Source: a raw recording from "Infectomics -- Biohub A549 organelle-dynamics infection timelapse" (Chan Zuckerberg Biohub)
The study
Live human lung adenocarcinoma cells (A549) carrying a fluorescent organelle reporter are imaged in 3D over time on Mantis, a combined label-free and light-sheet microscope. With this marker the archive holds uninfected control fields (12), dengue virus fields at MOI 5 (12) and Zika virus fields at MOI 5 (6).

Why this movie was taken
It is one of the six Zika virus fields, all from well C2, in a collection made to follow organelles during infection; it was not chosen for what it shows. Top panel: fluorescence, green = SEC61B (endoplasmic reticulum), a projection that may not span the cells' whole depth, gamma 0.7, fixed contrast; the brightest parts can saturate. Bottom panel: label-free phase of the same field, one plane. The listed viral sensor (magenta) shows only background in this well, so no channel reports which cells are infected. 50 frames, 30 min apart, 4 to 28.5 h after infection (taking the archive's 'hours post perturbation' as the first frame); virus was added before filming. 0.170 µm per pixel. Bleaching, drift and focus are uncorrected. Fields of one well can overlap, so they are not independent replicates.

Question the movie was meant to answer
Do the endoplasmic reticulum and the form of the cells change over a day after Zika virus is added, and if so how and when, compared with uninfected cells?

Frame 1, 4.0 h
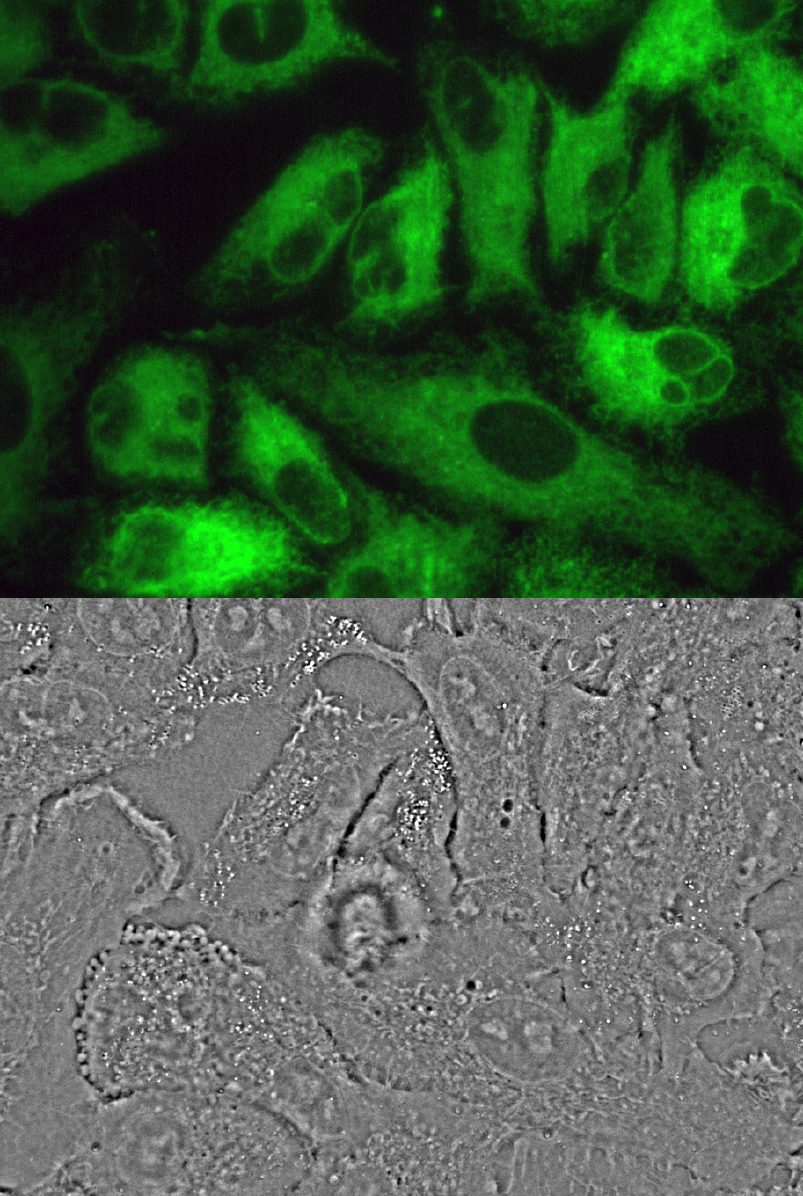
The endoplasmic reticulum (ER) of these A549 cells is a continuous membrane system that includes the nuclear envelope, dense membranes around the nucleus and a finer tubular network toward the cell edge. SEC61B, a subunit of the translocon through which new proteins enter the ER, marks all of it. Zika depends on this organelle: in other work, its RNA genome is translated at ER membranes and copied in pockets that bud into the ER, which can gather into masses beside the nucleus. The movie asks whether such remodelling, or a change in cell form, becomes visible over a day.

At 4 h the ER looks largely ordinary, as expected if any virus that has entered is only beginning translation. SEC61B rims the nuclei, fills the perinuclear cytoplasm and thins into a lacy network in well-spread cells, while phase shows nucleoli and refractile granules, probably lipid droplets or lysosomes. Reporter level differs greatly between cells, so brightness alone cannot indicate infection.

Some features to watch are already present: several cells have lobed or multiple nuclei, one with three envelope-bound compartments, and one cell has a beaded, blebbing margin and ER-free areas. Such early abnormalities probably reflect this cancer line or prior stress, though an early viral effect cannot be excluded.

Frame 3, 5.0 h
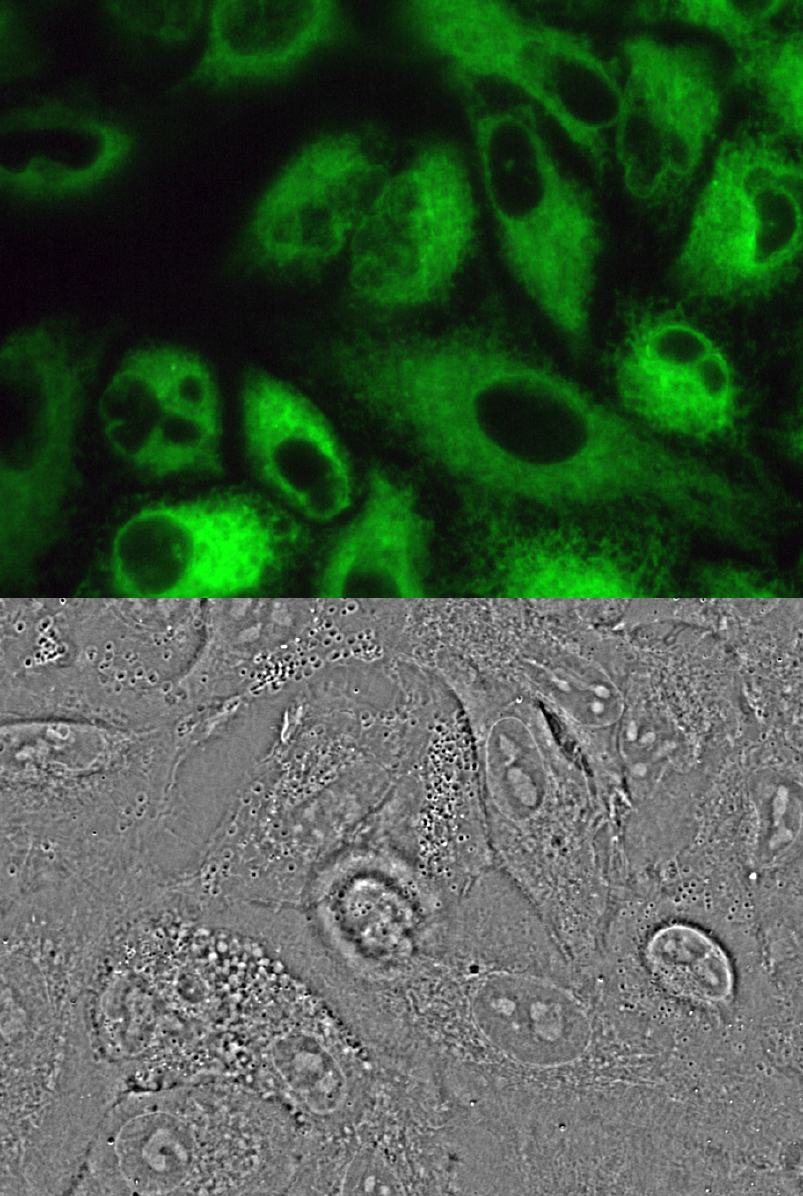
The cells are crawling and reshaping while their ER stays continuous, so this hour mostly shows ordinary A549 motility. The narrow cell near the field's centre moves its nucleus about 10 µm toward a tapering, pointed end, so that point is probably its leading side, and its ER follows the new outline without breaking up. SEC61B still forms lace at the edge of spread cells, with no new perinuclear mass distinct from the dense ER already there.

The cell with the compartmented nucleus changes most. Its ER draws in from a one-sided fan to a compact ring around the nucleus, and phase now outlines that nucleus strongly, suggesting a partly retracted, thicker cell. Its envelope remains intact; the smallest compartment has left view, perhaps by rotation. Stress or early rounding before division are both possible.

The blebbing cell keeps its ER-free areas and is now crowded with vesicle-like bodies, though a focus shift, which also turns granules from bright to dark, sharpens them. Neither change identifies infection.

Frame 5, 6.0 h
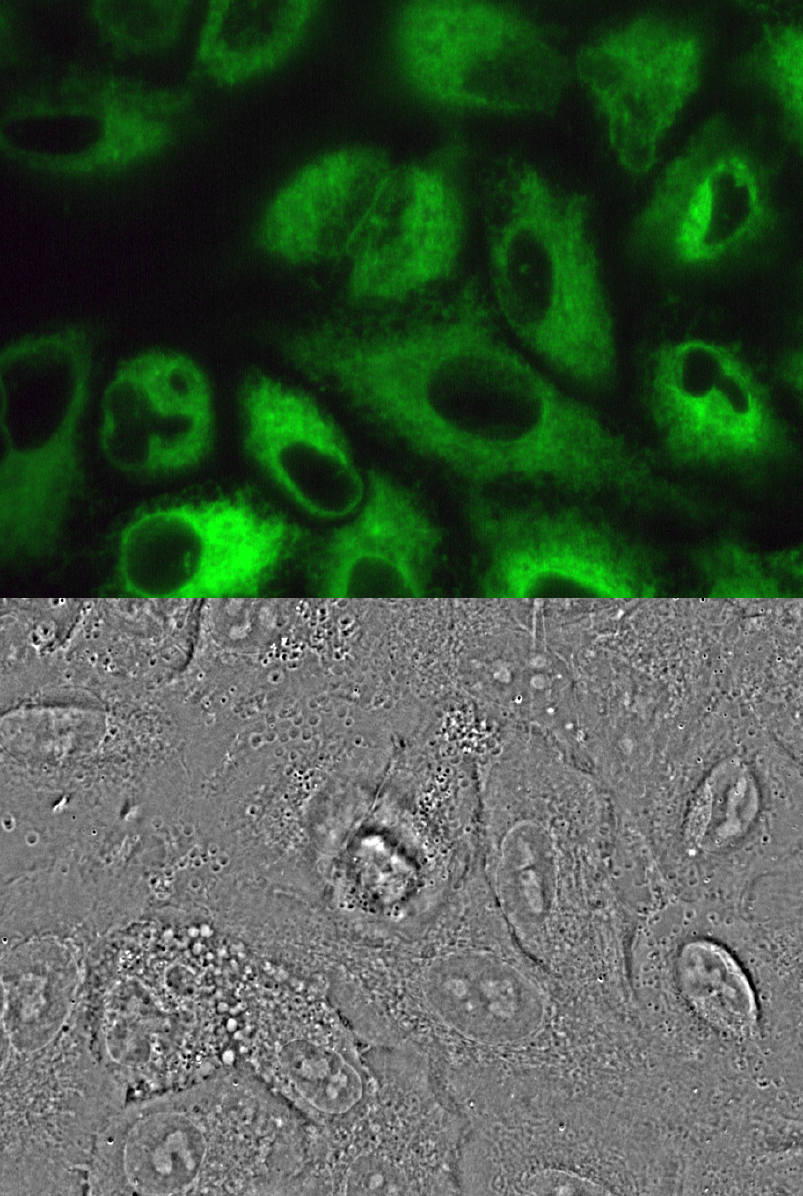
The cells keep migrating, and the narrow cell now shows its polarity clearly: it advances toward its pointed end while the opposite extension withdraws and its nucleus recentres. Its ER stays continuous throughout.

The compact cell's two nuclear compartments now join through a narrow neck, so they are probably lobes of one nucleus; a shift in orientation or focus could have exposed the link. The envelope persists, giving no sign of mitotic entry.

In the cell with the notched nucleus, SEC61B becomes increasingly confined to a dense crescent in the notch as the surrounding ER dims. Zika replication membranes can gather there, but this ER was dense at 5 h, and retraction or refocusing could produce the same change. In the blebbing cell, ER-free areas partly merge, suggesting continuing vacuolation or nuclear reshaping. General dimming of the peripheral lace probably reflects focus or bleaching.

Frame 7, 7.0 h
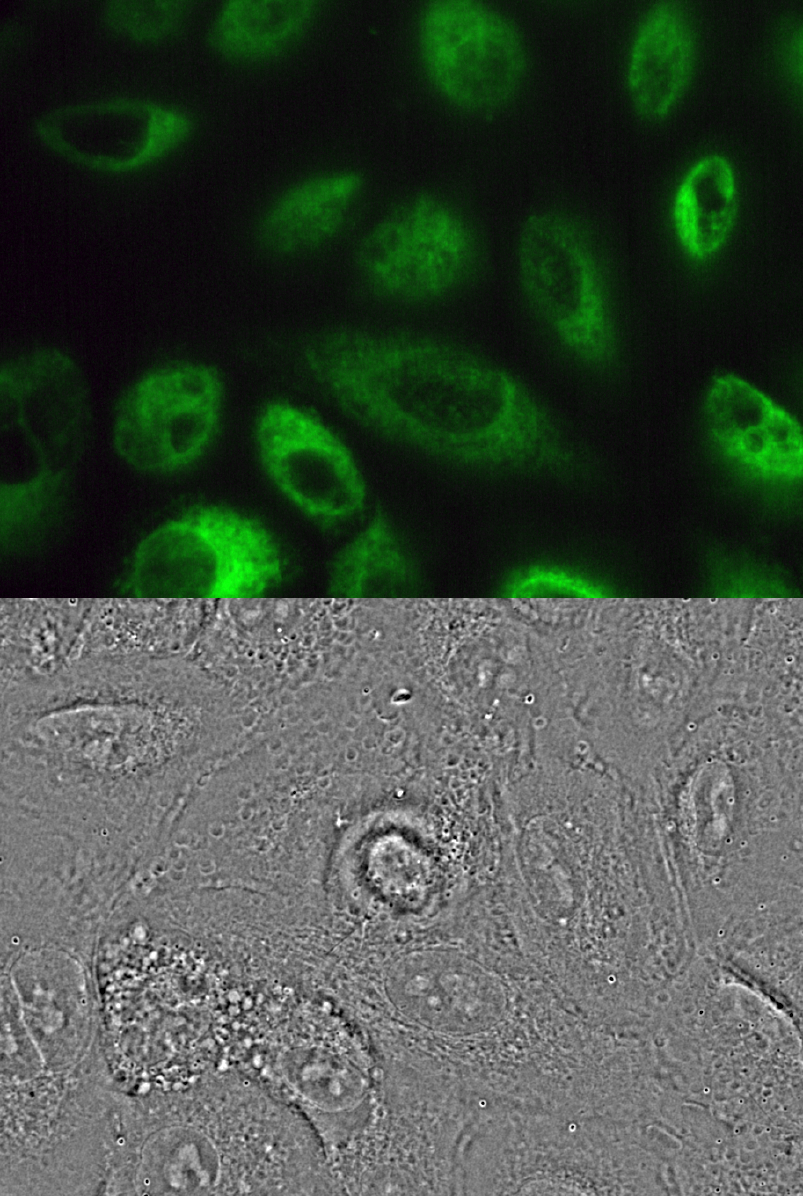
The cells stay broadly spread and keep their ER between 6 and 7 h; the apparent collapse of the network is mostly optical. Peripheral SEC61B persists to 6.5 h, then disappears from nearly every cell within one interval as membrane texture appears over several nuclei. Phase still shows broad cytoplasm, so the fluorescence plane has probably moved up to the thicker domes of the cells, above their thin lace-bearing margins.

In the cell with the notched nucleus, surrounding ER reappears at 6.5 h, so the increasing confinement I described at 6 h was probably focal rather than replication-membrane growth. The cell with the lobed nucleus moves toward the field's edge, and its ER now outlines several rounded spaces, perhaps further lobes or vacuoles.

The blebbing cell remains packed with vesicle-like bodies, consistent with continuing stress. Its ER-free areas look smaller, but the new plane prevents calling this recovery. Nothing here identifies infection.

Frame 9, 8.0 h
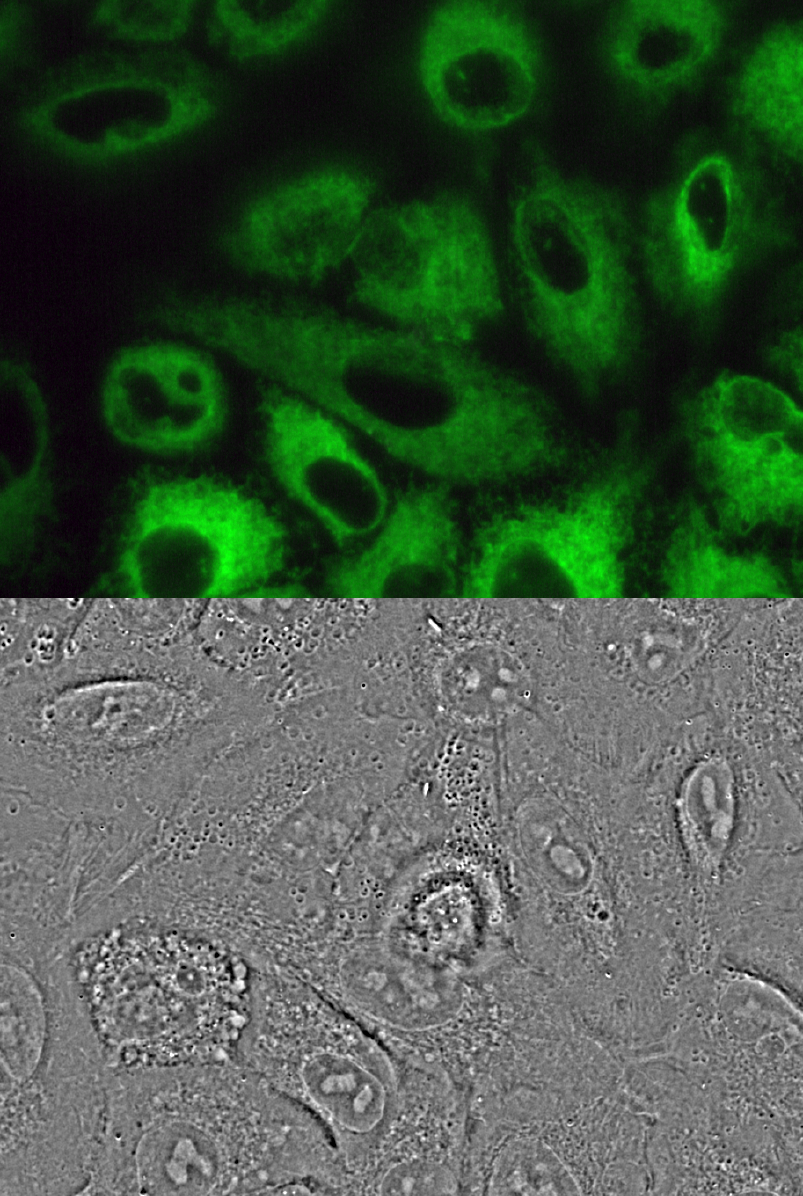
The cells have kept an extended ER: SEC61B lace returns to many margins by 7.5 h, and membrane texture clears from most nuclei to leave dark interiors ringed by envelope. Such a coordinated return supports a focal cause for the apparent collapse at 7 h, with the fluorescence plane now back nearer mid-nucleus, so it is not evidence that ER regrew. No new juxtanuclear mass stands out.

The blebbing cell still has large ER-free spaces, so their smaller look at 7 h was also focal. An indented central space and a small round one, matched by a ring in phase, could be a misshapen nucleus with a separate lobe or a vacuole. Its granule-rich body becomes more compact and pulls away from the narrow neighbour, probably through stress-related retraction.

A refractile rounded body shifts about 10 µm, uncovering nuclei beneath. Without a matching SEC61B outline, it is probably a loosely attached, perhaps dying cell lying above this plane. Infection remains unproven.

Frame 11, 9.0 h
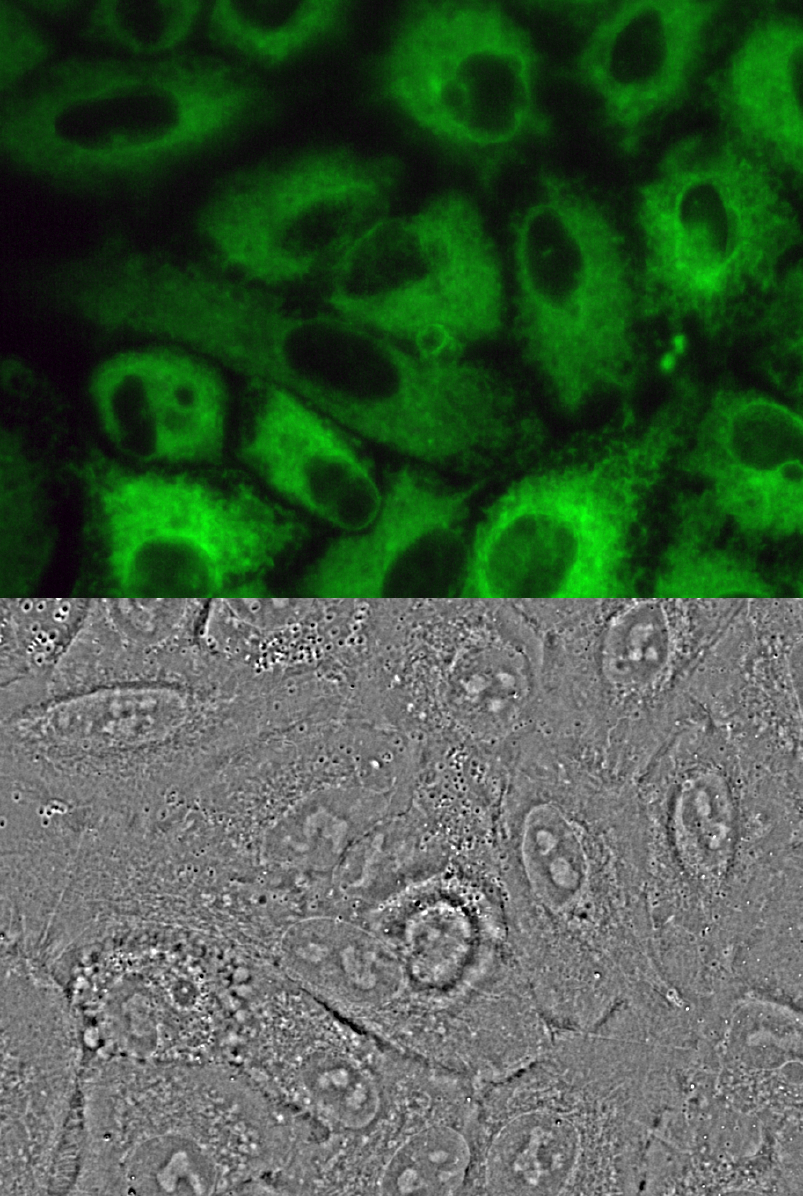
The cells continue to migrate and spread with their ER intact. In the elongated central cell, the nucleus advances about 10 µm toward the longer extension while nearby nuclei barely move, so this is real nuclear movement within a crawling cell. Its SEC61B network moves with it.

The blebbing cell partly re-spreads: its ER broadens from a rounded to an angular outline, and its vesicle-rich margin again approaches the small, narrow neighbour. The retraction I described at 8 h was therefore temporary, and this cell is stressed but still active. Its small round space persists while the larger one changes shape, leaving nuclear lobe or vacuole unresolved.

A SEC61B ring about 5 µm wide sharpens by 8.5 h beneath the refractile rounded body. This corrects my earlier statement that the body had no matching signal, although the ring is smaller than the body and could be ER of the cell below wrapping around it. Clearer nuclei in the paired cells probably reflect focus. No juxtanuclear mass suggests Zika replication.

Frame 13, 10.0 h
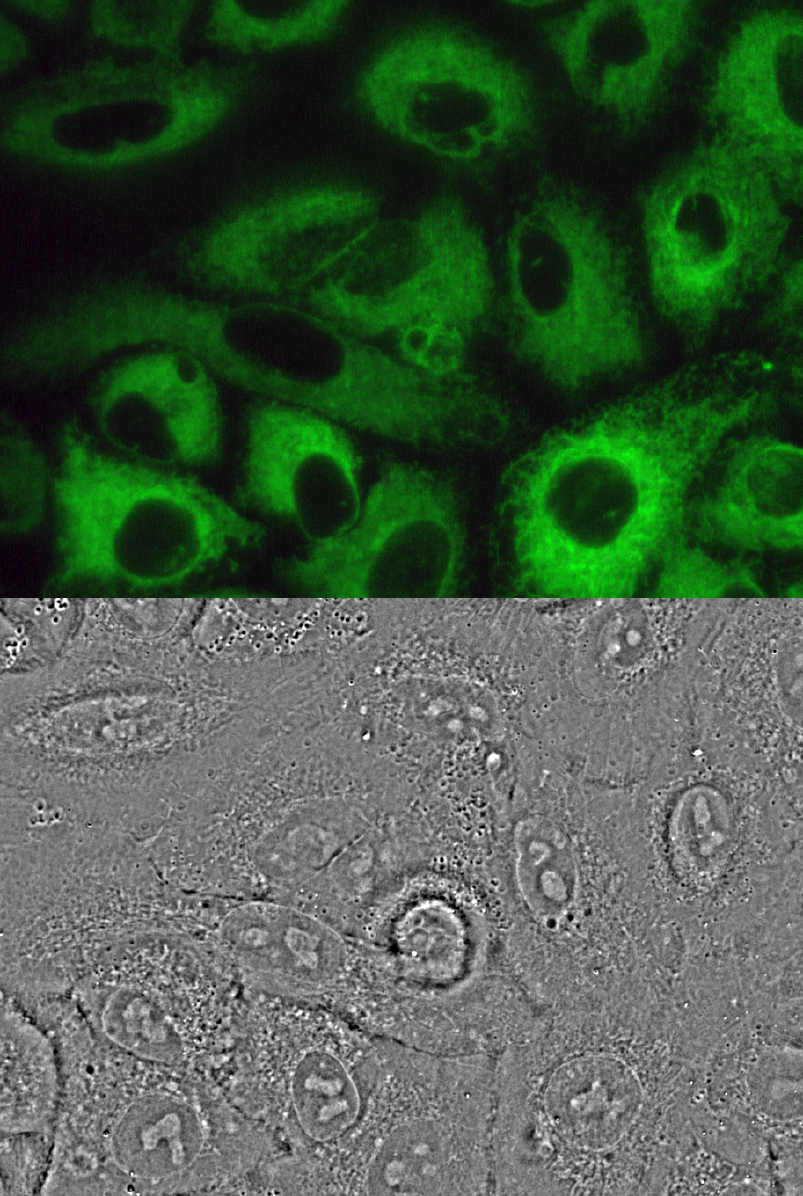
The cell I have followed as blebbing flattens again. Its margin still carries vesicle-like bodies at 9.5 h, but by 10 h most are gone and the cell lies flatter, with one clear nucleus and nucleoli in phase, although its cytoplasm remains crowded with granules. SEC61B rims that nucleus, so the larger ER-free space is nuclear. The small round space has moved away toward the cell edge, making a vacuole or separate micronucleus likelier than an attached lobe.

In the cell above the central pair, the nuclear space becomes scalloped and then bordered by several small SEC61B-lined compartments. They could be envelope lobes or vacuoles pressing on the nucleus. In other work Zika can cause vacuolation, but rotation could also reveal lobes.

The refractile body's single ring becomes two adjoining rings, nearly matching its width, so it more probably contains ER itself, though wrapping or engulfment remains possible.

The elongated central cell's nucleus advances another 10 µm or so, and ER elsewhere stays lacy, without a replication-like mass.

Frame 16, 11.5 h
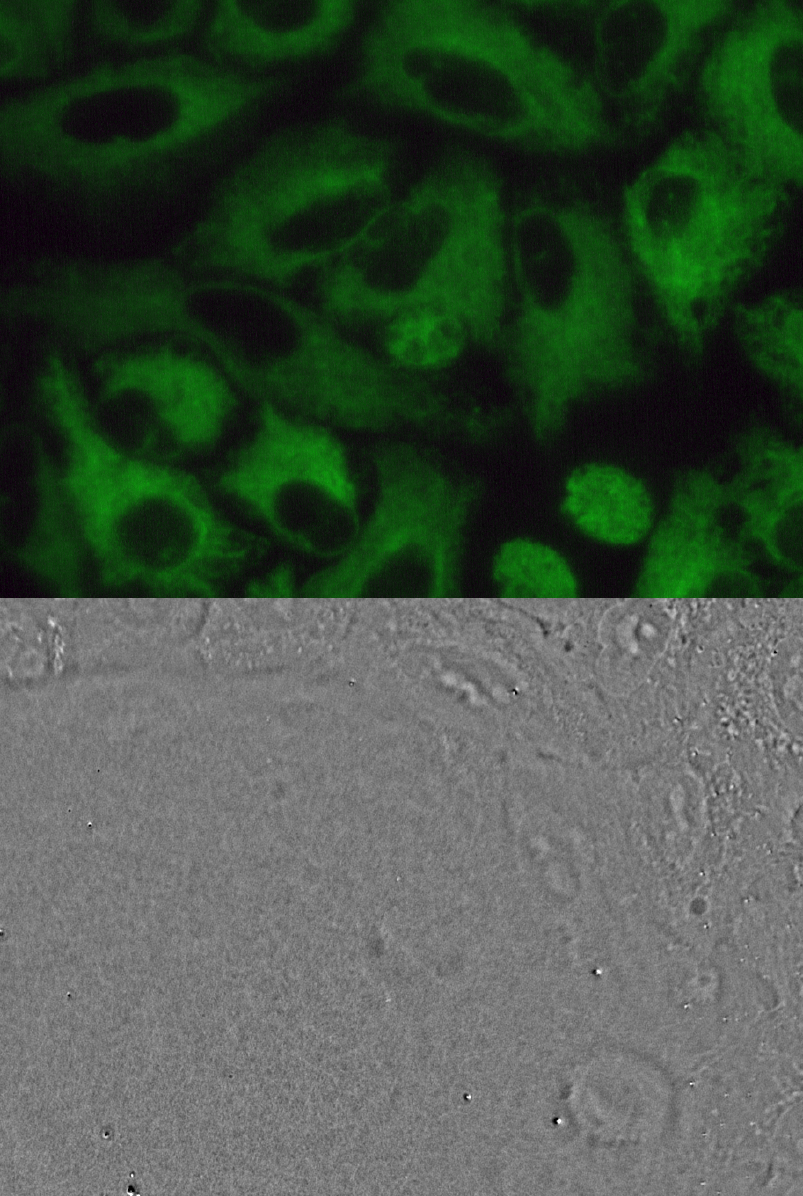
The brightest SEC61B cell appears to divide. Its nucleus is still ringed by ER, with nucleoli, at 10.5 h; by 11 h that ER-free space and the nucleoli are gone and ER texture runs across the cell centre. Neighbouring nuclei stay dark, so nuclear envelope breakdown is likelier than a focus shift. By 11.5 h two compact, ER-filled bodies, the complete one about 16 by 12 µm, occupy its place, most likely daughters in late mitosis. Chromosomes are unlabelled and one body is cut by the field's edge, so collapse into dying fragments remains possible. Division would show that this cell can still cycle, but not that it is uninfected.

In the cell with the scalloped nucleus, the small SEC61B-lined compartments recede and a smoother oval space is left by 11.5 h, which weakens my suggestion of progressive vacuolation.

SEC61B shows that the other cells persist, so the vanishing phase detail and general dimming at 11.5 h are not cell loss or ER loss.

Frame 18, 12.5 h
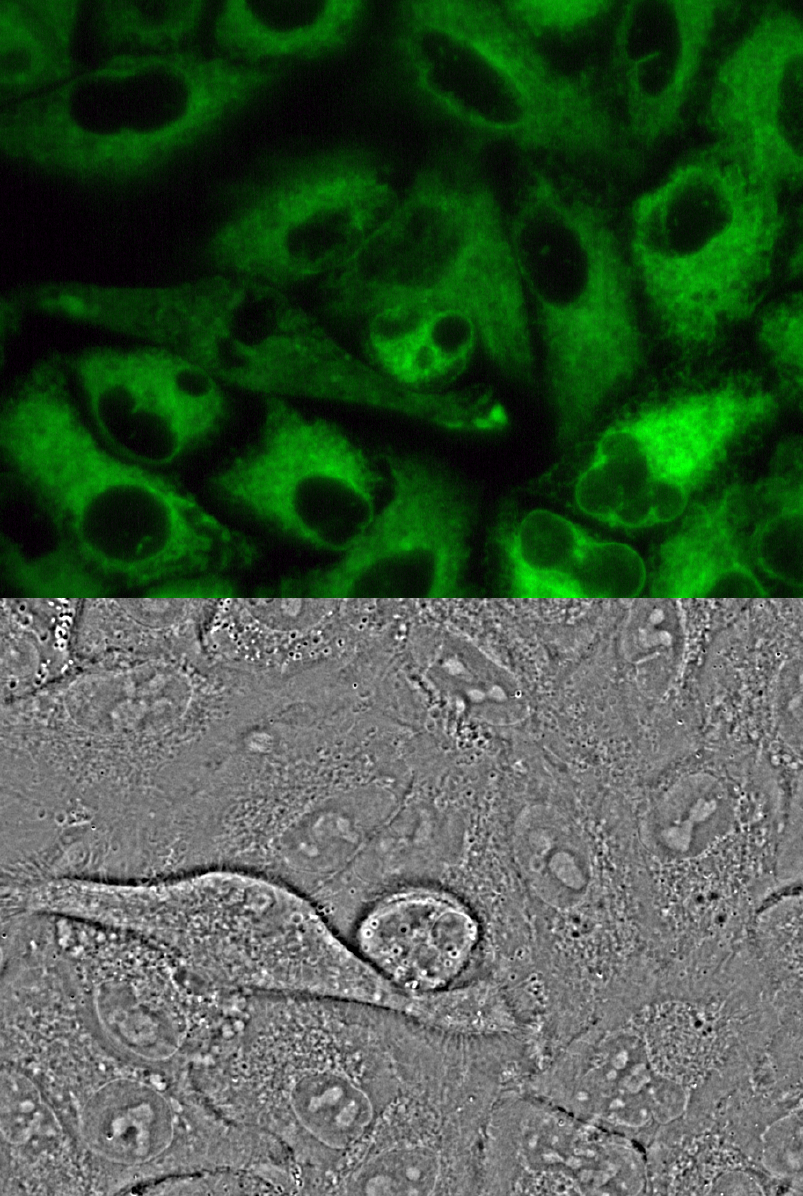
The brightest SEC61B cell did divide: its two ER-filled bodies have become two spreading daughters, which rules out the dying fragments I kept open at 11.5 h. By 12 h SEC61B lines newly enclosed nuclear spaces. By 12.5 h these have enlarged into lobed nuclei with nucleoli in phase, while dense ER gathers to one side and lace extends outward. The lobes probably reflect envelope sealing around incompletely gathered chromosomes; similar nuclei existed at 4 h, so they need not be viral.

The elongated central cell abruptly contracts between 12 and 12.5 h. Its margins draw into a thick spindle fringed by probable retraction fibres, SEC61B concentrates at one tip, and its clear nuclear space shrinks to irregular gaps. Neighbouring nuclei stay open, so general defocus is unlikely. Mitotic rounding, stress retraction or early death are possible.

The refractile body's SEC61B outline now nearly matches its phase outline and encloses several cavities, strengthening the case that it holds its own ER.

